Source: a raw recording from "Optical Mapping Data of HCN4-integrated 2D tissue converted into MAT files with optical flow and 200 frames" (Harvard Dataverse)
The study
A deposit of 25 high-speed optical mapping recordings of cultured 2D cardiac tissue described as HCN4-integrated (HCN4 is a pacemaker channel), processed in Matlab with optical flow (not shown). The project README lists neonatal rat ventricular cardiomyocytes and calcium imaging; both are inferred to apply here.

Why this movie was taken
It is one recording of the collection, not chosen for its content. File-name code 1 is undocumented, perhaps dish or camera position; recordings sharing it appear mostly to be repeats of one tissue. Grey level is the authors' normalised signal, brighter meaning higher intracellular calcium (inferred). It shows change over time, not anatomy or single cells; dark grey can be resting tissue or no tissue. The baseline was removed, apparently by a temporal high-pass filter, so darkening below baseline and slow recovery can be artefacts. The README lists a 3 x 3 pixel spatial filter. Single view, fixed contrast, 164 x 164 px enlarged 2x. The 300 frames, each the mean of two, cover stored frames 201-800 of 4000. Frame rate, pixel size, indicator, HCN4 cell location and any pacing or drug are unknown.

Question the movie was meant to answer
How does the signal change across this tissue over time, where, and does any pattern repeat?

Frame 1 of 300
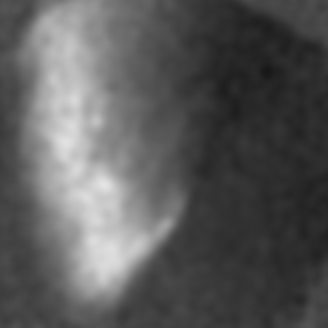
The tissue is a cultured sheet of cardiac muscle cells, probably neonatal rat ventricular myocytes, coupled by gap junctions so that excitation spreads from cell to cell. In such cells each action potential opens L-type calcium channels, the entering calcium releases more from the sarcoplasmic reticulum through ryanodine receptors, and SERCA and the sodium-calcium exchanger then clear it. HCN4 carries the inward "funny" current that helps pacemaker cells depolarise spontaneously, so HCN4-expressing cells could start beats here, although their location and any external pacing are unknown. The recording tests where calcium rises, how the rise travels and whether it repeats.

The sheet is already partway through an activation. Cells in a long band along one flank hold high calcium, while those across the opposite half sit at or below baseline, either resting or not yet recovered, since filtering can exaggerate that darkness. The calcium signal fades gradually into the middle of the sheet but ends abruptly along a hooked limb at the band's tip. That sharp edge could be an advancing front, where release is fast, or a line of block or poor coupling. The curved shape would suit a turning wave, but one frame gives neither direction nor re-entry.

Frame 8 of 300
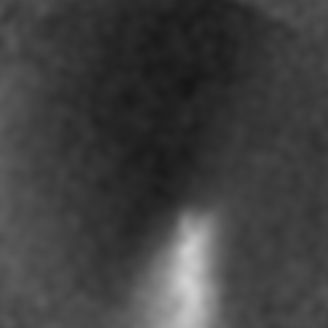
The calcium wave is sweeping around the sheet, and its inner end stays near the centre while the outer part travels. The flank band proves to be an activation front too: its outer side advances to the curved edge at one corner and to the edge of view, then the signal fades. The wave probably dies at the tissue border, where there are no further cells to excite, as the cells behind it clear their calcium. The hooked limb persists and swings toward the previously dark half. Its leading edge advances into cells at baseline and its trailing side fades, so the sharp edge was a moving front, at least away from the tip, rather than fixed block.

The inner tip shifts little, then widens, as if starting to turn. Strong front curvature can slow conduction because few excited cells must depolarise many resting neighbours; a local obstacle or refractory cells could do the same. This pivoting favours a rotating wave, but a full circuit is needed to show re-entry.

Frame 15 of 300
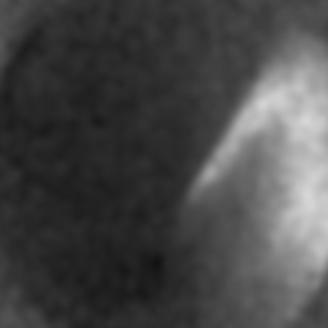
The activation is now wheeling around its inner end: the outer cells fire in a broad sweep toward the sheet's border, while the tip stays almost where it was. From that pivot the front draws out into a thin, oblique limb. The limb's sharp side creeps into cells at baseline at roughly 0.4 times the speed of the outer front. A strip of high calcium narrows when conduction is slow or the transient is brief. Here slow conduction is enough: cells in the limb keep calcium above half-peak for about 4.9 movie frames, no less than the 4.3 to 4.5 of cells farther out, although the spatial filter could hide a small shortening. Strong curvature or incompletely recovered cells would slow the front. Slow conduction across fibres or a local defect could also explain the straight edge.

Between the limb and outer band, cells excited earlier are already losing calcium, leaving a recovering wedge. The signal again stops at a curved edge, strengthening the case for a tissue border. Rotation continues in the same sense, but no circuit has closed yet.

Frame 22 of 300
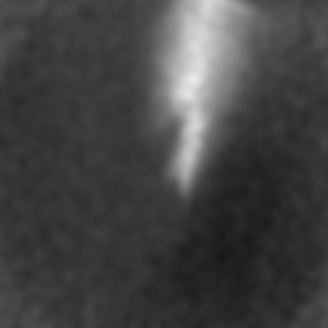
The wave keeps turning counterclockwise about its nearly stationary inner tip, and the flank it has just crossed relaxes. Cells there lose their high calcium, presumably as SERCA and the sodium-calcium exchanger remove it, although filtering may deepen the darkness behind the wave. The active tissue is now a single wedge, narrow at the pivot and broad toward the border, as expected if outer cells are crossed faster than those near the centre. The limb stays fairly straight while it swings, which weakens the earlier idea that a fixed linear defect shaped it; a small defect at the pivot remains possible.

Late in the interval the front becomes uneven. Outer cells begin to fire ahead of their neighbours, a short segment lags as a notch, and cells beside the tip also start to activate. The lagging cells are probably less well coupled or less recovered. The softer, wider leading edge suggests conduction is speeding up into the tissue ahead. The circuit is still open.

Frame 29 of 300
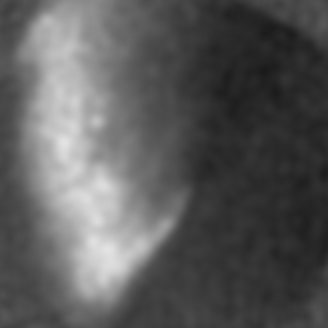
The wave breaks out into the resting half of the sheet, sweeps round its pivot and completes its first circuit: the sheet is back almost exactly in its frame 1 state, 28 movie frames later. Cells there have recovered enough to be excited again by the same wave, so this is re-entry. The lagging notch shifts outward with the front and smooths away over about five frames as those cells fire, so it marked a delay rather than lasting block. The front then moves quickly to the far flank, and the active band broadens. Faster conduction explains the breadth, since the calcium transient is no longer here than in the thin limb.

Near the pivot, cells on the far side of the tip now fire, redrawing a thin, sharp-edged limb that advances slowly while the tip wanders only slightly. The limb-and-wedge pattern has thus re-formed, favouring a rotor or an anchored wave over a fixed line of slow tissue. One tiny spot stands out among its neighbours and stays brighter as they fade. It reaches a higher peak but declines on a similar time course, so a larger calcium signal fits better than slow clearance.

Behind the wave, relaxation stops at a curved line, beyond which the signal stays at baseline, further supporting a tissue border.

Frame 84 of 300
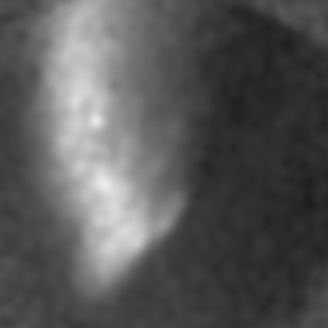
The sheet is sustaining re-entry: after the first closed circuit the wave has made roughly two more turns, each re-exciting cells that have recovered since the last. It travels counterclockwise from flank to flank and back around the same central pivot, and its pattern returns almost unchanged after about 28 movie frames. The current state is slightly earlier in the turn than the last one. Such a rotor needs no pacemaker to drive it, so HCN4 activity need not explain this rhythm.

The tip stays in a small central area, shuttling along a short oblique path about 7% of the view's width on each turn. That fits either a stable functional core or a wave anchored to a small defect. The thin limbs and stepped front recur at similar places, which suggests that lasting differences in coupling or fibre direction help shape conduction.

The tiny bright spot also returns in place. Its cells give a calcium signal about a third larger than their neighbours' but lose it over a similar time, which points to a locally larger signal rather than slow clearance.

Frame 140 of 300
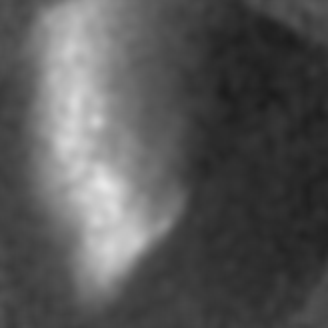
The sheet is still sustaining the same re-entrant wave two turns later. Its calcium front passes counterclockwise through every sector and returns to nearly the same shape and strength. It now lies slightly farther along the flank than at the last note, so a turn takes just under 28 movie frames. With no drift of the pivot and no obvious alternation of strong and weak turns, the cells appear to recover similarly each time.

Turning is uneven, and in the same way on both sides: a thin limb swings slowly beside the pivot, then the front spreads quickly across the flank beyond, and half a turn later the opposite side does the same. The step in the front recurs too, supporting lasting differences in coupling or fibre direction over random delay. The tip's confinement still fits either a stable core or a small anchor.

Cells ahead of the front have lost their high calcium, probably leaving an excitable gap that helps the wave persist. Their signal is not flat: it creeps up from below baseline until the front arrives. The baseline filter could produce this slow recovery, so it should not be read as pacemaker activity, and calcium cannot establish electrical recovery.

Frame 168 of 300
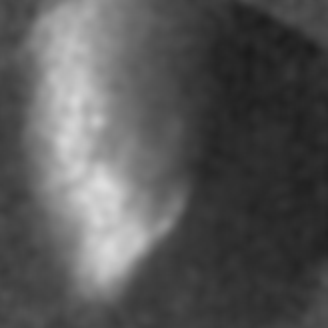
The sheet completes one more counterclockwise re-entrant turn and returns to almost the same state, with the flank active, the same stepped front and a thin limb reaching the pivot. The front is at most slightly farther along, so the period is still close to 28 movie frames.

This is a stricter test than the last note's: comparing states two turns apart could have hidden a strong-weak alternation, whereas these are consecutive turns. Calcium strength and active width are closely matched, so obvious alternans is absent at this phase. The cells probably have enough time to restore their calcium release and excitability, although normalisation and filtering could hide small differences.

The wave again ends at curved limits on several sides as it passes, which suggests a rounded sheet. A circular imaging aperture or mask could produce the same outline, so the tissue border remains likely but unproven.

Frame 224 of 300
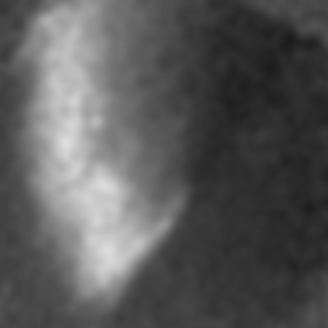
The sheet is still held in the same counterclockwise re-entry. Two more turns return the flank to matching calcium strength, stepped front and pivot, with the front again slightly farther along. The period therefore stays just under 28 movie frames, with no sign of drift, wave break-up or strong-weak alternation.

The turn's unevenness has a twofold symmetry. A thin limb forms on opposite sides of the pivot along roughly the same oblique axis, and each time the cells then fire in a broad, stepped breakout. States half a turn apart look much like one another rotated by 180 degrees. Conduction is about three times faster along that axis than across it, including well away from the pivot, where curvature matters less. The pivot is stretched the same way: cells in a thin strip about a quarter of the view long give only a weak calcium signal. Direction-dependent conduction, probably from aligned cells with better end-to-end than side-to-side coupling, explains this more simply than one slow patch or patchy coupling. Aligned rat ventricular cultures conduct up to 2.6 times faster lengthwise (PMC5554264). A narrow obstacle could add to it. Fibre orientation is not visible here, so alignment remains a guess.

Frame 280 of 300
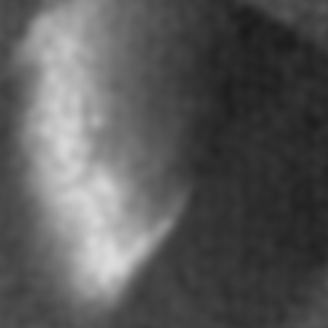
The sheet is still running the same counterclockwise re-entrant wave. Over two more turns, the front again passes from the flank around the pivot to the opposite side and back. Flank, stepped front and limb return at similar calcium strength, with the front slightly farther along. Over seven turns since frame 84, the period has stayed just under 28 movie frames, with no drift, break-up or strong-weak alternation seen.

Each half-turn takes about 14 frames and repeats the slow limb and fast breakout on the opposite side. This supports direction-dependent conduction, although an elongated core or obstacle remains possible.

Cells ahead of the wave stay slightly below baseline, recovering slowly until its front reaches them, and no separate focus fires in the resting half during this turn. If HCN4 cells are there, the wave probably excites them before their slow funny-current depolarisation reaches threshold, as fast rhythms capture slower pacemakers in other cardiac tissue. Their location is unknown, so this is a guess. The tiny bright spot returns in place, indicating a lasting local difference.

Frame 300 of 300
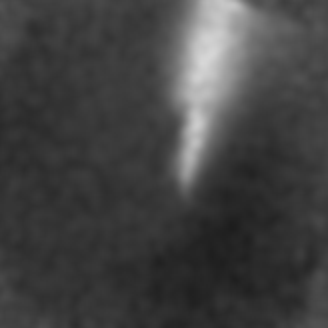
The sheet carries the re-entrant wave through roughly another 0.7 turn and is still sustaining it when the recording ends. Calcium falls along the first flank while a thin limb swings slowly round. Cells beside the pivot then fire, and the wave breaks out quickly across the opposite flank. A second limb forms there and, as the flank behind it relaxes, becomes the narrow end of a wedge. The wedge's outer part now leads its inner part by a small step, much as the first limb looked half a turn earlier, just before its own breakout. Direction-dependent conduction remains the simplest explanation, with an elongated core or obstacle still possible.

The tip stays within the central area. Most cells outside the wedge are at or below baseline. Cells typically hold calcium above half-peak for only about 4.4 of the 28 frames in a turn, so it is probably cleared well before the wave comes back, leaving room for an excitable gap, although the filter may shorten this time.

Over nearly eleven turns in all, activation repeats without visible break-up or a competing focus. How it began, what anchors it and whether HCN4 contributes remain unanswered by this movie.

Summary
The sheet behaves as a network of coupled cardiac muscle cells sustaining one re-entrant wave. In such cells the action potential probably triggers calcium entry and store release, current through gap junctions excites neighbours, and pumps and exchangers then clear the calcium. The wave is already present at frame 1, with high calcium along one flank. By frame 22 it has moved counterclockwise around a central pivot while the flank relaxes. The first circuit closes at about frame 29, and about 10.7 turns fit in the movie. Beats recur every 27.9 movie frames (56 stored frames) at every site measured; time in seconds is unknown. Within each turn a thin limb swings slowly, then cells fire in a broad breakout, twice on opposite sides. There is no break-up, competing focus or alternation (odd and even beats differ by under 2%). Re-entry needs no pacemaker, so the movie neither shows nor excludes an HCN4 contribution.

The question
The movie answers clearly how the signal changes, where, and whether it repeats. Calcium rises and falls in each sector as a counterclockwise wave passes, pivoting in a small central area and fading near curved limits that probably mark the tissue border, though an imaging aperture could look the same. Frames 1, 84 and 224 show the same flank activation; frames 22 and 300 show nearly the same wedge on the other side, ten turns later. At one central-flank line, the kymograph shows eleven evenly spaced activations of similar strength. The movie only partly answers why: calcium alone cannot separate a free rotor from an anchored wave, and its origin and HCN4's role are not shown.

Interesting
1. Slow limbs and fast breakouts recur on opposite sides of the pivot. Conduction is about three times faster along one oblique axis than across it, and two other recordings of apparently the same tissue share this axis. Cell alignment is the likely reason: aligned rat ventricular cultures show ratios of 1.4 to 2.6 (PMC5554264), and wave curvature may add to the contrast here. I am sure of the pattern, fairly confident of alignment. Pacing from the centre, then staining actin and connexin 43, would test it.

2. The wave turns about a thin strip of weak calcium signal, about a quarter of the view long and lying along the fast axis, and it neither drifts nor changes period. In two other recordings with matching fine texture the pivot lies elsewhere and the cells in this strip give a full-sized signal. A permanent hole is therefore unlikely; a functional core stretched along the fibres fits better, although weaker anchoring remains possible. Voltage mapping and structural imaging of the core, then attempts to move the wave by field shocks, could test this.

3. A tiny spot brightens on each passage (frames 1, 84, 224). Its calcium signal is about a third larger than its neighbours' but declines over a similar time, so its cells may release more, hold more dye or lie more densely, rather than clear calcium slowly. It is also bright in other recordings of this tissue. I am confident it recurs in place, not about the cause. Unfiltered ratiometric calcium imaging, then staining for SERCA, HCN4 and nuclei there, would test this.

